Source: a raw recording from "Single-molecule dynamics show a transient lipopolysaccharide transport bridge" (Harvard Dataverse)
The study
One subunit of the LPS transport machine (LptA, B, C, D or E), which carries LPS from the inner to the outer membrane, is dye-labelled and filmed by TIRF in bacteria, inferred to be live Escherichia coli. Other movies vary the labelled subunit, the LptC form expressed, or LpxC inhibition, with controls.

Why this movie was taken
It is one of several 0.1 s per frame tracking recordings comparing LptB with and without arabinose induction of LptC(G153R), a mutant with disrupted binding to LptA. This one is induced (dose unknown). Yellow to white: labelled LptB, the cytoplasmic ATPase of the inner-membrane complex (tag and exact dye unknown). Blue: cell bodies from one inverted phase-contrast still taken about 44 s earlier, repeated in every frame and possibly offset. Only the coverslip side of cells is lit. The 150 frames, 0 to 15.2 s, begin a 51 s recording; no stimulus during it. Cropped field 30.7 µm wide, 0.080 µm per pixel, lightly smoothed, static background subtracted, fixed contrast with the brightest objects saturated, no bleach or drift correction. Spots can vanish by bleaching, blinking or leaving the lit zone; some may be dye on the glass.

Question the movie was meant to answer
How do single LptB molecules behave over time in cells induced to express LptC(G153R), compared with uninduced cells?

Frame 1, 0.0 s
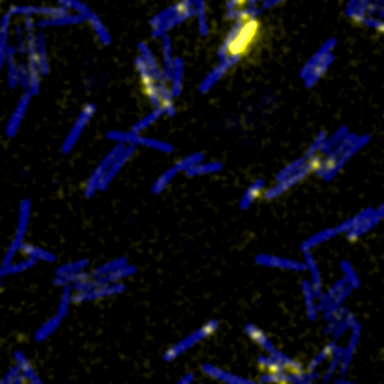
These are rod-shaped cells, inferred to be *E. coli*, each enclosed by an inner membrane, a periplasm and an LPS-coated outer membrane. From other work, LptB dimers sit on the cytoplasmic face of LptF and LptG and hydrolyse ATP to extract LPS from the inner membrane. They push it through LptC, then along a periplasmic bridge of LptA to LptD and LptE, which insert it into the outer leaflet. An assembled bridge physically ties the inner-membrane complex to a slow-moving outer-membrane partner. Labelled LptB should therefore stay nearly still while bridged and diffuse along the inner membrane when not. LptC(G153R) binds LptA poorly, so its induction tests whether losing that joint frees LptB.

Labelled LptB is sparse here: many cells show no clear spot, while others carry one or a few, some near a pole, as in the isolated cell with one at each end. Fainter haze over some clustered cells could be fast-moving LptB, out-of-focus dye or autofluorescence. One cell is filled with saturating signal, probably a damaged cell that took up excess dye, and says little about single molecules. A single frame cannot separate bridged from free LptB; that needs the spots' motion and persistence.

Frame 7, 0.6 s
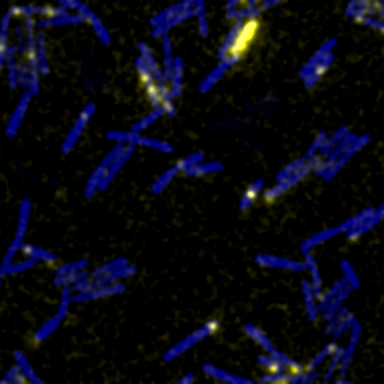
LptB shows mixed behaviour within 0.6 s: some molecules hold their place while others change position or disappear within a few frames. The brightest spot in the crowded group near the bottom does not move measurably. A neighbour there, two spots in the fan-shaped cluster and, after an initial shift of about 0.4 µm, the spot in the short cell stay within a few tenths of a micrometre. Such confinement fits complexes still bridged to the outer membrane, perhaps through remaining wild-type LptC, but 0.6 s is too short to exclude slow diffusion or dye on the glass.

LptB near one end of the isolated narrow cell instead eases about half a micrometre inward, as an unbridged complex might. Elsewhere, two spots between neighbouring cells fade within about 0.3 s, while another appears at the far end of that group by 0.1 s and stays. These are probably different molecules, since overlapping cells and blinking make a single path untraceable. The isolated bottom cell loses its spot at one pole by about 0.5 s and keeps the other; bleaching or diffusion out of the lit zone could explain this.

Release by LptC(G153R) cannot yet be judged without the uninduced comparison.

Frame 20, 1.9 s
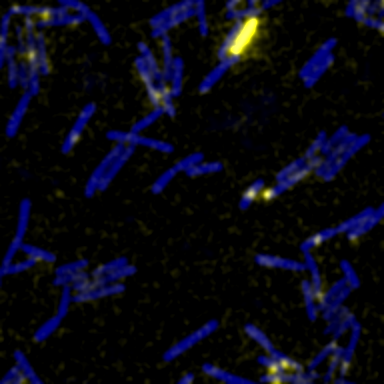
LptB now shows two kinds of behaviour more clearly, and the isolated narrow cell holds at least two molecules. One there, which began near an end, creeps a few tenths of a micrometre further toward mid-cell, as an unbridged complex would in the inner membrane. A second lights up roughly 1.7 µm away at 1.4 to 1.5 s, while the first is still faintly visible, so no single complex crossed the cell.

By contrast, LptB at the pole facing the short cell stays within about 0.3 µm, although it dims from 1.2 s and is bright again by 1.6 s, more like a blinking dye than a complex that left and returned. A spot in the upper-left cluster wanders only a few tenths of a micrometre. Both fit bridged complexes, or slowly diffusing ones. The remaining polar molecule in the isolated cell at the bottom lasts until about 1.2 s and is gone by 1.5 s, more like bleaching, blinking or leaving the lit zone than slow drift.

The short cell's spot blurs, vanishes and returns, so its LptB is not steadily confined, and the dimmer spots of the bottom group rearrange around one bright spot that stays put.

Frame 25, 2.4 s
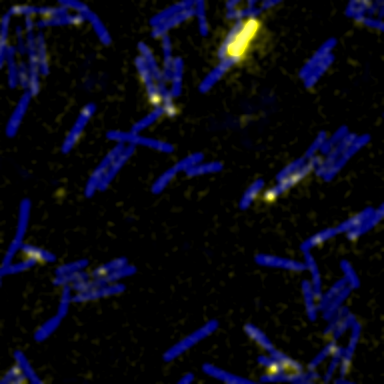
LptB is still split between molecules that hold position and molecules that quickly become untraceable. The complex at the pole facing the short cell stays within about 0.3 µm, as it has since the previous interval, which fits a bridged complex. A spot in the small stacked group at lower left appears by 2.1 s and barely moves through 2.4 s. At the base of the fan-shaped cluster, LptB resolves into two persistent spots from 2.1 s.

Other molecules are less steady. That pole appears to be the end of the elongated cell, and a second LptB lights up farther along it from 2.1 s and brightens by 2.4 s, more than 2 µm from the polar one. Weak signal between them at 2.3 to 2.4 s could be a third, faster-moving LptB. The upper-left cluster's spot is nearly gone by 2.4 s, probably bleached, blinked or out of the lit zone.

The isolated narrow cell shows LptB near both ends at 2.2 s, again at least two molecules. A faint spot also persists outside any cell outline, probably dye on the glass, so stillness alone does not prove bridging.

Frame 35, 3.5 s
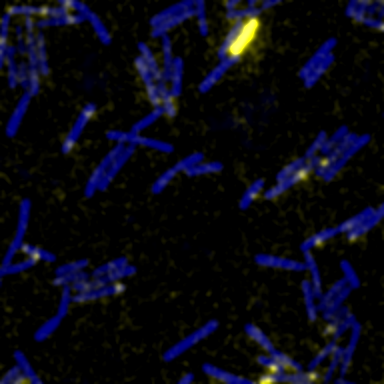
LptB complexes that had held still longest are now dropping out where they sit, while other LptB creeps slowly along its cell. The complex at the pole facing the short cell stays in place until 2.7 s, then fades without a traceable departure. At the base of the fan-shaped cluster, one spot is gone by 2.7 s, while its neighbour stays within a few tenths of a micrometre until 3.2 s and is lost by 3.3 s. Disappearing in place fits bleaching or blinking better than release followed by slow drift, although fast diffusion could also blur a freed complex.

The other LptB in the elongated cell stays compact and traceable but moves roughly 0.6 µm away from that pole between 2.4 and 3.4 s. In the isolated narrow cell, one LptB likewise moves about 0.7 µm toward its pole while the other stays near the opposite end. Such slow, continuous paths fit complexes diffusing in the inner membrane better than bridged ones, although a slow outer-membrane partner could also carry a bridged complex.

In the stacked group, one spot is lost by 3.0 s and another appears by 3.2 s at the end of a different cell, so probably a different molecule.

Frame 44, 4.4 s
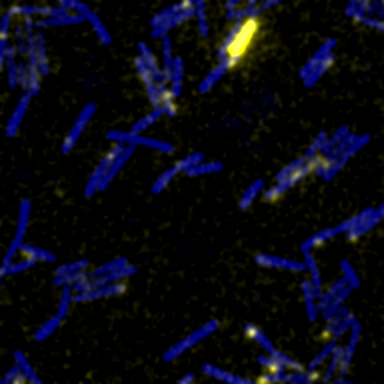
LptB in the elongated cell now varies in shape and brightness without being lost, while other complexes hold nearly still. Its spot stays within about 0.4 µm through 4.1 s; by 4.3 to 4.4 s it dims and the signal lengthens along the cell, but a peak can still be followed there. A complex diffusing slowly among fainter, faster-moving LptB would look like this, as would nearby molecules lighting up. Signal also returns at the pole facing the short cell, flickering between 3.7 and 4.4 s, so its earlier loss may have been blinking rather than bleaching, or another molecule has arrived.

In the bottom group, LptB appears at one cell's pole, clear by 3.8 s, and stays within a few tenths of a micrometre through 4.4 s, which fits a bridged or slowly diffusing complex. The older bright spot nearby has not moved measurably or gone dark since the start, which is what dye stuck to the glass or an immobile aggregate would do. The isolated narrow cell loses its upper spot by 3.7 s while the LptB at its other pole lasts to about 4.4 s, again showing two molecules. Some LptB is therefore still slow during LptC(G153R) induction, but whether it is bridged cannot be read from these spots.

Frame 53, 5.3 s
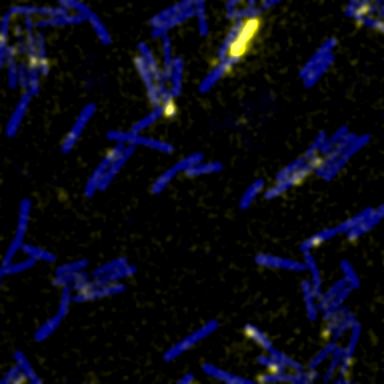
LptB in the elongated cell stays traceable and wanders slowly, rather than drifting away. It is bright and compact at 4.6 to 4.7 s, dims and shifts about 0.3 µm at 4.9 s, then is compact again by 5.0 s. The brief loss of sharpness coincides with a dip in brightness, so blinking or motion during the exposure explains it more simply than a bridge breaking and re-forming. The neighbouring spot flickers and shifts about 0.7 µm between 4.9 and 5.0 s, possibly a diffusing LptB or a second molecule.

LptB at the base of the fan-shaped cluster brightens from 5.0 s and saturates at 5.2 to 5.3 s, probably molecules overlapping there. In the upper-left cluster, two spots appear by about 5.0 s and hold.

The bottom group's polar LptB still stays near its pole, despite dimming at 4.9 s. The stacked group's end spot is lost by 5.0 s, without a traceable exit. A spot that appears at about 4.6 s just outside the cell touching the saturated one stays within about 0.1 µm, probably dye that has landed on the glass. It is stiller than most LptB inside the cells.

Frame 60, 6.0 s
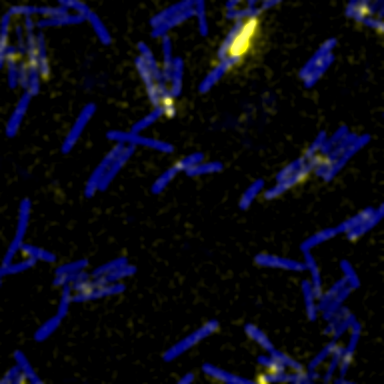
Several LptB complexes that had stayed put end abruptly where they sat, without being seen to move off. The polar one in the bottom group, there since about 3.8 s, is bright at 5.7 s, dim at 5.8 s and gone by 5.9 s. At the bend of the right-hand chain, LptB had kept to one place, within about 0.4 µm, since 1.4 s and is fading by 6.0 s. It moved a little more than dye stuck on the glass does, so it is a good candidate for a bridged complex. The flickering spot in the paired cells below the fan-shaped cluster is also lost. In other work an inner-membrane protein, TatA, diffuses at about 0.13 µm² per second [PMC4276291], or a few tenths of a micrometre per frame here, so LptB released from a bridge should often reappear nearby. These losses therefore look more like bleaching or blinking, and do not measure bridge lifetime.

LptB at the base of the fan-shaped cluster resolves into two spots about 0.9 µm apart by 5.8 s, supporting more than one molecule there. The elongated cell's LptB stays compact from 5.4 to 5.7 s, then dims nearly in place. Mid-field LptB returns from about 5.6 s at a site that was faintly lit between 0.3 and 1.6 s, so a complex blinking there, or a second one binding at the same place, is possible.

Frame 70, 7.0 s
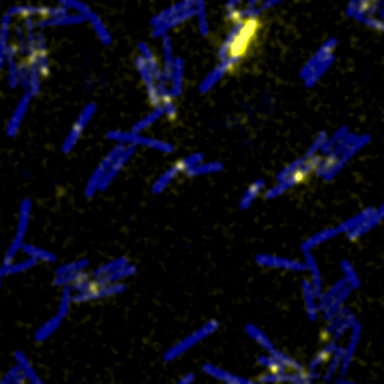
LptB in the isolated narrow cell now makes a slow journey. From a faint, intermittent position in the half of the cell where LptB was lit before, its signal creeps about half a micrometre or more toward mid-cell by 7.0 s. The steps are small and in sequence, which fits one complex diffusing slowly in the inner membrane, probably unbridged, better than a new molecule lighting up, although dark frames leave room for both.

LptB in the elongated cell stays traceable. Its spot sharpens by 6.2 s and is compact and saturating at 7.0 s, all within about 0.4 µm. The brightest moment probably contains more than one LptB.

The mid-field cell's LptB stays within a few tenths of a micrometre, and the long-lived spot in the bottom group does not move at all. Two neighbours of that bottom spot light and vanish repeatedly, more like blinking or brief visits than lasting confinement. At the fan's base, one spot is lost by 6.2 s while the other dims nearly in place. A still spot near the lower-right chain lies at the edge of the cell outlines, so it could be dye on glass.

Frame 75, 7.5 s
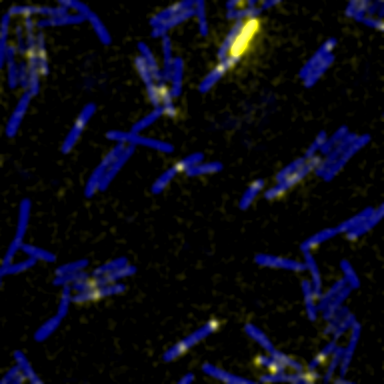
LptB in the elongated cell goes from held to spread out. Its saturating spot dims nearly in place through 7.2 s, then only diffuse signal along the cell remains by 7.4 to 7.5 s. That order suggests the bright complex bleached or blinked, exposing mobile or overlapping molecules, although release into fast diffusion remains possible.

The clearest movement is at the fan's base, where the upper LptB moves roughly 0.7 µm deeper into the cluster between 7.0 and 7.5 s. It stays visible as it goes, so this fits a complex diffusing slowly in the inner membrane, probably unbridged. The isolated narrow cell's LptB also continues toward mid-cell. In the cell touching the saturated one, a second spot shows beside the first at 7.4 s and is the brighter of the two, about 0.7 µm along the cell, at 7.5 s; the overlap favours two molecules over one that jumped.

Mid-field LptB has now stayed within a few tenths of a micrometre for almost 2 s, and the lower spot at the fan's base for about 0.4 s before dimming, so some complexes still appear confined. The isolated bottom cell regains LptB at one pole and nearer its other end, so its earlier loss need not have been permanent bleaching; blinking or newly arriving molecules are also plausible.

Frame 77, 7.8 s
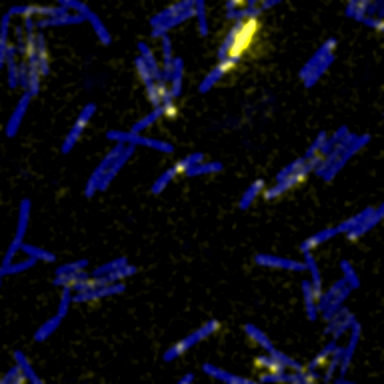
LptB in the cell touching the saturated one still looks like at least two molecules. Two spots sit side by side at 7.7 s, about 0.8 µm apart, and then merge into one short streak between those positions by 7.8 s. The merging could mean that one or both are diffusing, although glare from the saturated neighbour adds uncertainty.

LptB in the elongated cell beside the short one stays smeared along the cell through 7.7 s, then a compact spot appears at 7.8 s, some 0.7 µm from the brightest point at 7.5 s. That could be a mobile complex pausing or a different molecule lighting up.

Elsewhere LptB stays confined: the mid-field complex has now held for about 2 s, and the lower spot at the fan's base brightens in place. The isolated bottom cell's polar spot dims without moving off, more like blinking or bleaching than release.

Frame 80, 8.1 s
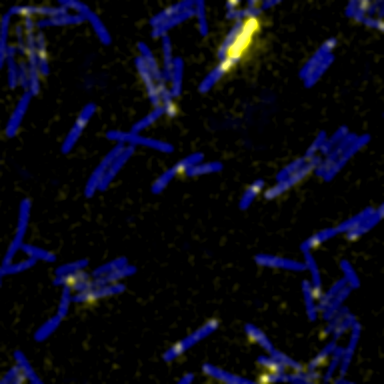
LptB in the short cell makes a traceable movement. Its spot starts at the pole at 7.8 s and shifts inward along the cell in successive small steps, roughly 0.5 µm in all by 8.1 s. This fits a single complex diffusing slowly along the inner membrane, probably unbridged, although three steps cannot establish its mobility and overlapping molecules remain possible.

LptB in the neighbouring elongated cell spreads faster: compact at 7.8 s, broad at 7.9 s, then only diffuse signal along the cell by 8.1 s. Fast diffusion would do this, as would loss of one dye over mobile neighbours.

In the cell touching the saturated one, LptB tightens from a streak into a spot and stays within about 0.2 µm, so the merging in the last note did not lead to sustained diffusion. Mid-field LptB still holds after about 2.3 s, though dimmer. Slow and mobile LptB therefore still coexist during LptC(G153R) induction.

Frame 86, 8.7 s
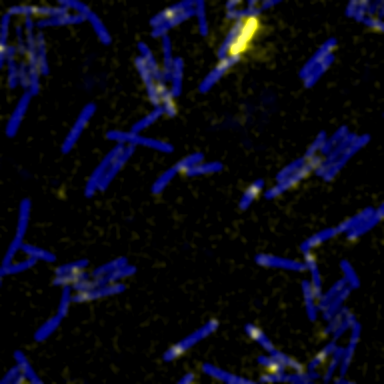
LptB in the short cell stops its inward drift and stays within about 0.3 µm through 8.7 s. It may have switched from diffusing to bridged, but random steps in so small a cell, or a second molecule there, could look the same.

LptB at the fan's base is on the move: its lower spot eases inward and then, at 8.6 to 8.7 s, reaches about 0.6 µm from where it was at 8.1 s, with its signal stretched along the cell. This fits a complex diffusing slowly, perhaps after losing its bridge, though neighbours could add the smear. The second LptB, deeper in the cluster, is the one that crept there from the base over the past few seconds; it now stays near its new site and flickers, so the same molecule can travel and then linger.

LptB in the cell touching the saturated one shifts about 0.6 µm at 8.3 s, returns, then dims, although glare and overlapping molecules make its position uncertain. Mid-field LptB nearly vanishes at 8.4 s and weakly recurs at its site after about 2.9 s, probably blinking. The elongated cell's LptB stays diffuse.

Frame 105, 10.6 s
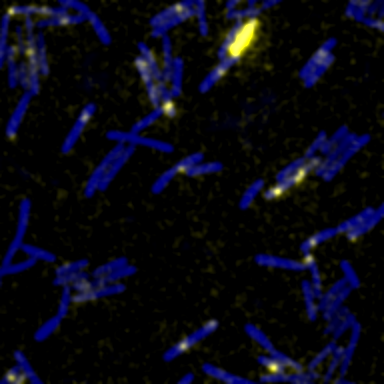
LptB mostly stays traceable over this interval but wanders, rather than sitting still. In the cell touching the saturated one, a spot becomes clear by 9.0 s and moves about 0.4 µm away from its bright neighbour by 10.6 s. In the elongated cell, a compact spot replaces the diffuse signal by 9.0 s and stays within about 0.5 µm through 10.6 s. A second spot shows faintly there from 10.0 s, is clear at 10.3 s, and shifts about 0.3 µm toward the pole. In the isolated narrow cell, LptB has now passed from one half of the cell to the other by 9.3 s and lingers there. These paths fit complexes diffusing slowly in the inner membrane, though a slowly moving outer-membrane partner could also carry them.

The short cell's spot moves about 0.4 µm after 9.6 s and is gone by 10.3 s; the new spot is in a different cell, so it cannot be that membrane complex moving over. At the fan's base, a compact spot lights near the tip from about 8.8 s while signal still lies farther in, so it is probably a second molecule and does not show that the moving one regained its bridge.

Mid-field LptB has recurred around one site for 4.8 s, but has shifted by up to about 0.5 µm, which makes glass-bound dye unlikely there. The bottom group's bright spot remains fixed, as stuck dye would be.

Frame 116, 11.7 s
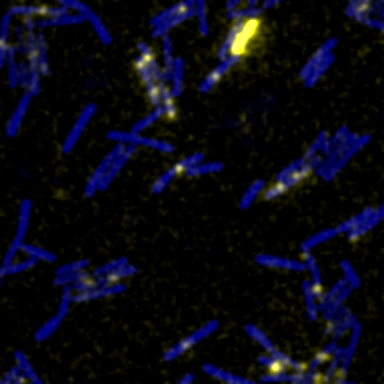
Several LptB molecules stay within a small area while others shift by roughly half a micrometre, so both behaviours persist during LptC(G153R) induction. At the fan's base, one saturating spot at 11.0 s resolves into two by 11.2 s. The outer one then moves outward in small steps, about 0.6 µm by 11.7 s, which fits slow, probably unbridged diffusion. In the cell touching the saturated one, LptB holds until about 11.3 s, smears, then is compact again some 0.3 to 0.4 µm farther along. It has now been moving away from its bright neighbour, on and off, for almost 3 s, which fits one slowly diffusing complex.

In the elongated cell, the outer complex stays within 0.4 µm until both spots broaden at 11.7 s. Mid-field LptB fades, then brightens close to its old site from 11.5 s, which fits blinking or rebinding at the same place; its small shifts argue against dye on the glass. The isolated narrow cell's spot and the bottom isolated cell's polar spot vanish nearly in place, more like bleaching or blinking than traceable release.

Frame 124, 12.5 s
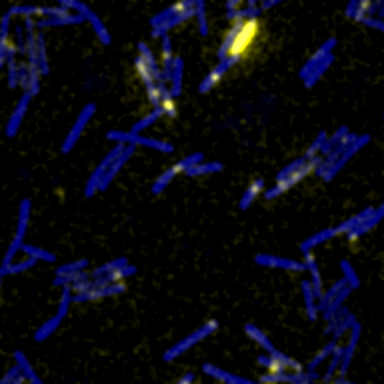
LptB divides between flickering at fixed sites and slow travel. In the fan-shaped cluster, one complex some way in from the base brightens to saturation by 12.2 s and dims again without moving more than about 0.2 µm. The outer LptB keeps edging outward until it fades at about 12.3 s, so its path since 11.0 s is continuous and fits slow diffusion. A bright spot then appears about 0.8 µm inward at 12.4 s. Weaker signal already lay near there at 11.7 s, so this is probably a separate molecule lighting up, not the outer one returning.

LptB in the cell touching the saturated one smears at 12.1 to 12.2 s, then is compact at nearly the same place, fitting a held complex with blinking or motion within the exposure. The elongated cell keeps two spots about 1.5 µm apart until they weaken by 12.5 s. A new LptB appears near the short cell's pole by 12.2 s, shifting by a few tenths of a micrometre, and another stays at one pole of the bottom isolated cell. Mid-field LptB has now recurred around one site for 6.7 s; a bridged complex wandering with its outer-membrane partner, or slow diffusion, would both fit.

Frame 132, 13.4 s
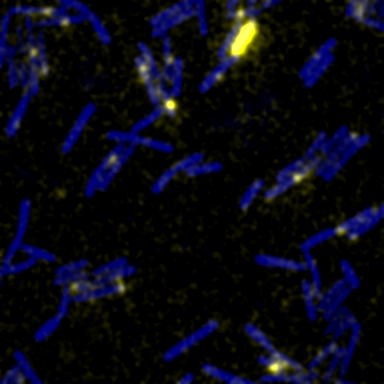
LptB mostly lights and dims near fixed sites, with little traceable travel. At the fan's base, its compact signal lengthens at 12.6 s, weakens by 12.9 s, then saturates again at 13.3 to 13.4 s within about 0.3 µm. This fits a confined complex with overlapping molecules blinking or arriving, better than release and long-range diffusion. In the elongated cell, LptB at the lower site dominates at 13.0 s and at the upper site by 13.3 s, roughly 1.7 µm apart. Both sites were occupied earlier, so separate molecules blinking is likelier than one shuttling complex.

The short cell's LptB shifts about 0.4 µm toward the pole at 12.6 s and is gone by 12.9 s; it may be diffusing. LptB in the cell touching the saturated one dims nearly in place. Mid-field LptB flickers and is lost by 13.3 s, after about 7.5 s around one site. A right-hand chained cell gains LptB that holds from 12.9 s, so some slow complexes persist despite LptC(G153R).

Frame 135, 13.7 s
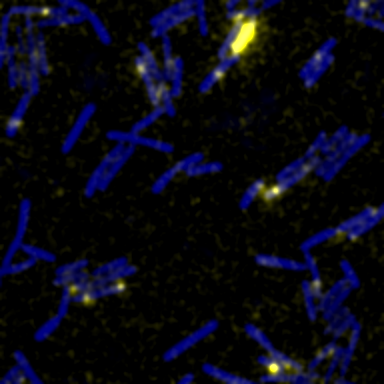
LptB in the elongated cell beside the short one now lights two sites at once: the upper spot, still there from the previous interval, is joined at 13.5 to 13.6 s by a lower one about 2 µm away, and only the lower, brighter one remains at 13.7 s. This overlap supports separate molecules over one shuttling complex. LptB also appears at the short cell's facing pole by 13.6 s and weakens at 13.7 s; it cannot have crossed from the neighbour.

At the fan's base, the saturating spot drops within one frame, leaving brief smeared signal at the tip, while LptB lights up about 1.3 µm away, holds through 13.6 s and spreads by 13.7 s. Release and fast diffusion could do this, but bleaching or blinking beside another molecule is at least as likely.

LptB in the cell touching the saturated one stays within about 0.3 µm. The bottom group's bright spot also stays put, but it has never moved measurably or gone dark, so it may be stuck dye and is weak evidence for bridging. The right-hand chained cell's spot fades in place.

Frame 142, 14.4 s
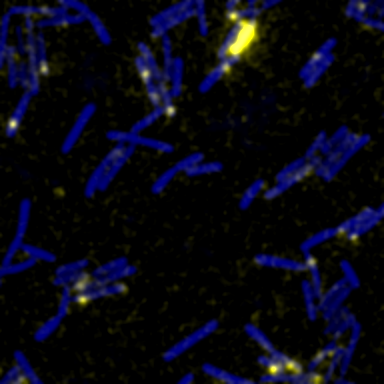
LptB in the cell touching the saturated one gives this interval's most ambiguous jump. It holds through 13.9 s and eases about 0.4 µm away from the bright neighbour by 14.2 s. A weak second spot then shows nearer that neighbour, and only this one remains from 14.3 s, about 1 µm from the old site. The brief overlap favours two molecules blinking, which would end the slow path followed since about 9 s, though one fast-diffusing complex crossing within an exposure is possible.

In the elongated cell, the lower complex stays within about 0.3 µm, then dims from 14.2 s, leaving diffuse signal along the cell by 14.4 s. Bleaching or blinking over mobile LptB fits, as would release into fast diffusion.

LptB returns at the fan's tip by 14.4 s, a site lit earlier. The cell below the upper-left cluster keeps a slow complex that shifts only a few tenths of a micrometre. A faint spot that has persisted outside any cell, and the equally fixed bright one in the bottom group, again show that stillness alone does not prove bridging.

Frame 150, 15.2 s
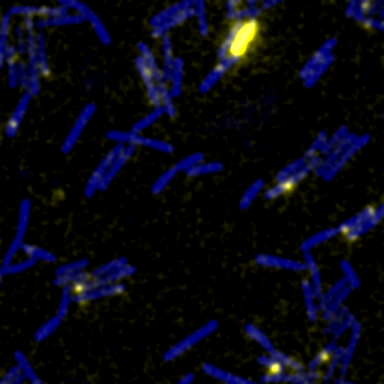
LptB ends the clip still split between slowly moving and untraceable molecules, with few that are truly still. In the fan-shaped cluster, the LptB farthest from the base creeps inward, about half a micrometre between 14.3 and 15.1 s, staying visible throughout. LptB in the cell touching the saturated one likewise drifts up to about 0.5 µm away from it in small steps while dimming. These continuous paths support slow diffusion within the membrane better than that cell's earlier jump did, though glare affects the apparent position.

In the elongated cell, the signal is compact near the upper site at 14.5 s, diffuse until 14.9 s, then compact and saturating by 15.2 s at a point between its two earlier sites. A mobile complex pausing, or a new molecule lighting up, would fit. LptB at the short cell's facing pole is lost just before, but cannot have crossed between cells.

LptB at the fan's tip fades near where it sat. The bottom group's bright spot has not moved measurably and is brighter than at the start, more like stuck dye or an aggregate than one bridged LptB. Whether the mutant frees more LptB than usual needs the uninduced comparison.

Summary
The Lpt machine moves LPS outward using ATP hydrolysed by LptB beneath LptF and LptG. LptC passes LPS to an LptA bridge reaching LptD and LptE, and is the inner-membrane docking site for LptA [PMC7237710]; G153R in LptC is detrimental to growth [PMC4986956]. A bridged LptB should be nearly still and an unbridged one should diffuse in the inner membrane.

Here, most LptB that could be followed was slow but not still, throughout the 15.2 s and with no overall trend. Followed for 0.8 s or more, it typically diffused at about 0.03 µm² per second, slower than the inner-membrane protein TatA (0.13) [PMC4276291]. The clearest paths were from the fan's base inward (5.5–9.1 s, about 1.3 µm), through the isolated narrow cell (6.3–11.4 s, more than 1 µm) and away from the saturated cell (8.9–14.2 s, up to about 0.9 µm). LptB in the elongated cell wandered around one region from 2.1 to 7.3 s. LptB at the bend of the right-hand chain (1.4–5.9 s) and mid-field (5.6–13.2 s) moved least, though more than stuck dye. The bottom group's bright spot never moved measurably or went dark, like stuck dye. Many spots vanished in place, which fits bleaching or blinking better than traceable release.

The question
Alone, this movie shows that with LptC(G153R) induced most traceable LptB drifts, and little of it is as still as stuck dye. Compared with sister recordings, that matters. When followed molecules were scored over 0.8 s, leaving out spots still present for almost the whole clip, about 6 to 9% of these stretches were nearly still (wandering under 0.08 µm) in four induced fields, this one included, against about 28 to 31% in two uninduced fields. Induction therefore goes with loss of a held LptB population, as expected if LptC(G153R) prevents bridging to LptA. Loss is not shown to be complete: some LptB still holds, perhaps through wild-type LptC, or is dye on the glass. Only two control fields were compared, and molecules too fast to follow were not counted. Blinking and overlap prevent reliable bridge lifetimes.

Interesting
1. Followed LptB mostly creeps, neither fixed nor fast. It could be a large unbridged LptB–LptF–LptG–LptC complex slowed by its surroundings, or a partly tethered one. Confidence is high for the creeping, low for the cause. Tracking LptB and LptD in two colours would show whether they move together.

2. Mid-field LptB signal recurs around one site after dark gaps (0.3–1.6 s, then 5.6–13.2 s), shifting by up to half a micrometre. This could be one blinking complex, or new complexes binding at an outer-membrane site. Confidence is high for recurrence, low for rebinding. Fixed-cell blinking controls would test it.

3. LptB signal is uneven between cells: the elongated cell and fan-shaped cluster light repeatedly, while others stay mostly dark. Labelling, expression or LptC(G153R) levels may differ, or some cells may lie outside the lit zone. Confidence is moderate for unevenness, low for cause. Measuring total LptB and LptC(G153R) per cell alongside mobility would test it.

